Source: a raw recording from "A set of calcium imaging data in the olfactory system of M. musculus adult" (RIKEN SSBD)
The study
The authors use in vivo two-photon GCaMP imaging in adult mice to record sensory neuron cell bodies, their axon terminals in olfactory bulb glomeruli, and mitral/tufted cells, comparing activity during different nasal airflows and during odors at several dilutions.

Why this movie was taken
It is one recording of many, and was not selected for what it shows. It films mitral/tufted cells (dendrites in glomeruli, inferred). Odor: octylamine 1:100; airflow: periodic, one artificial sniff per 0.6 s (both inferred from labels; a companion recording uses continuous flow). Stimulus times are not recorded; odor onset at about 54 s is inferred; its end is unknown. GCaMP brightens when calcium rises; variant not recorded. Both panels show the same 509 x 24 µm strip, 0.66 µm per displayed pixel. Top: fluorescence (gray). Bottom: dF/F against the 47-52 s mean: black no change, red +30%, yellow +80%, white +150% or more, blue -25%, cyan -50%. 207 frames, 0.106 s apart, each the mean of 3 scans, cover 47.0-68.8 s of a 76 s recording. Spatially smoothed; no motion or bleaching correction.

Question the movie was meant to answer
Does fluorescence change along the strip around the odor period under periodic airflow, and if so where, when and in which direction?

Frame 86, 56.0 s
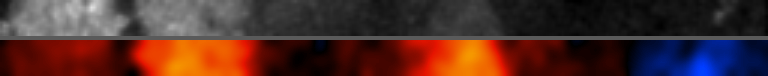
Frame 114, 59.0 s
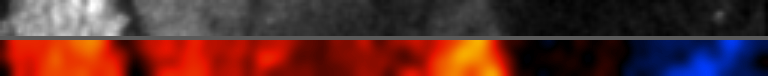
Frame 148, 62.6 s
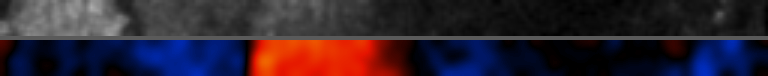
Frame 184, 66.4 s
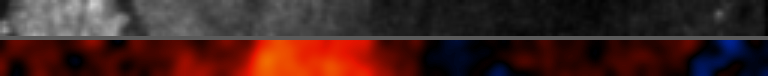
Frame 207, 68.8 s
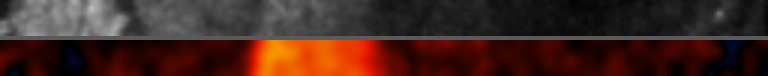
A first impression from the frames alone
After-bursts appear in the two glomeruli with the clearest airflow rhythm before odor, not in the strongest odor responders. Seen: the odor-activated segment reaches about +140% during odor and the brightest glomerulus about +110%, yet afterward both stay near or below baseline with no large bursts. The active glomerulus and its neighbour had the clearest pre-odor sniff rhythm, and they alone show large after-bursts. Inference: after-burst size seems to follow airflow sensitivity rather than odor response size, as expected if odor multiplies an existing mechanosensory drive. It is harder to explain by uniform trace odor, unless the two silent glomeruli have a higher threshold or deeper adaptation. Only four glomeruli are in view.

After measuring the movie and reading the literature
Airflow bursts grow after odor in two glomeruli
In both of two trials with pulsed air, two of four odor-excited glomeruli (the clusters where smell signals are relayed) answered each air puff about two to three times more strongly for a few seconds after the odor stopped, while the others did not; whether leftover odor or the air itself drives this is untested.

The deciding tests could not be run: no odor sensor, no dilute octylamine, no trial of a flushed line, only one field. Whether the air after odor is clean is therefore unknown, and the cause stays untested. One test came out against the first reader: a common multiplier of airflow drive fails in G4.

What is seen. Before odor, several glomeruli brighten with each artificial sniff. Octylamine excites four. When it ends all fall to or below baseline; then two of the four resume with bursts larger than before, G3 after about 1 s and G2 after about 2 s, in 2 of 2 periodic trials. Peak gains are 3.0 and 2.4 for G3, 2.9 and 2.1 for G2. Averaged over the whole window, G2 in the second trial is not above its pre-odor size (1.22 [0.56-1.85]), because its bursts fade within about 6 s.

The first reader's contrast is half right. G2 is itself among the strongest odor responders, reaching the top of the scale, so after-bursts do not avoid them. The airflow ranking holds in displayed dF/F but depends on the unsubtracted offset.

Airflow sensitivity is not sufficient. G4 follows airflow and odor, yet its rhythm falls to about 0.7; a dim region that follows airflow stays at about 0.9 (2 of 2 trials).

Airflow probably contributes. Large after-bursts are missing in 2 of 2 continuous-flow trials. In both periodic trials G2's bursts settle within 0.11 cycle of clean-air timing, against 0.31 during odor. Against this: G3 in the second trial ends at +0.14, past its odor phase; G2's first, small window is near odor phase; in one of two continuous trials G2 shows a small late rhythm; and leftover odor would also be pulsed by sniffs and steady under continuous flow. I put glomerulus-specific enhancement of airflow responses at about 50%, residual odor at about 35%.

Averaging three scans weakens the rhythm by 5% and drift is below a pixel, so processing did not make the pattern; the 22 s excerpt cuts off the end of G3's decay.

The nearest paper opened, PMC13116878, reports airflow drive differing between glomeruli; its change after odor is what would be new. The probable source, Iwata and colleagues 2017, could not be opened and may plot these traces.

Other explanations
1. Residual octylamine exciting only the two most sensitive glomeruli; about 35%.
- For: decay over 5-8 s; slow G2 rise in 2 of 2 continuous trials and small rhythm in 1 of 2; G3 late phase in Oca_7; G2 first window near odor phase.
- Against: settled G2 phase in 2 of 2 trials; bursts follow a silence; G3 shows only about +1% under continuous flow, though steady trace odor could adapt.
- Deciding test (dilute octylamine, odor-free line, gas sensor) not possible here.

2. Uniform multiplication of mechanosensory drive; about 5%. G4 should grow about 2-fold; it fell to 0.69-0.76.

3. Release or rebound from inhibition in the bulb, alone; about 8% (it could also be the mechanism of the best explanation). For: silence of about 1 s (G3) and 2 s (G2) first. Against: no rebound of this size in the continuous trials despite equal or longer silence.

4. Motion, scatter, saturation, averaging or display; about 2% for the pattern. Sharp borders, different phase in G2 and G3, both trials, sub-pixel drift. The unsubtracted offset does distort rankings of dF/F.

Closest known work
NEAREST OPENED: PMC13116878. It states that airflow drives about 50% of glomeruli at the input and about 80% at mitral dendrites, with sizes differing between glomeruli (citing Iwata 2017). Same: glomerulus-specific airflow drive. Left as new: that drive being larger for seconds after odor in some glomeruli only; not found in the passages read.

Others opened (passages):
- PMC7378796: sniff-locking in sensory and mitral/tufted signals.
- PMC3027679: rat mitral/tufted cells following nasal airflow.
- PMC6397952: mitral/tufted responses to concentration decrease between sniffs; an OFF-type signal, but not several seconds of enlarged clean-air bursts.
- PMC8127944: rebound after inhibition as the reason to include 1 s after a plume.
- PMC7073388: respiration-locked glomerular calcium.

Abstract only: PMC3578271 (juxtaglomerular cells coding odor offset); PMC4585128 (habituation after 30 s odor, opposite direction).

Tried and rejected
Motion, saturation, 3-scan averaging and scatter from G3 were checked; the rhythm in G4 and Dim does not grow when G3's does. Ranking by displayed dF/F was dropped as offset-dependent. Regression across glomeruli was not done (4-5 units). Dim during odor was not used: its phase jumps about 0.4 cycle, perhaps scattered light. G1 phases after odor are too noisy to use.

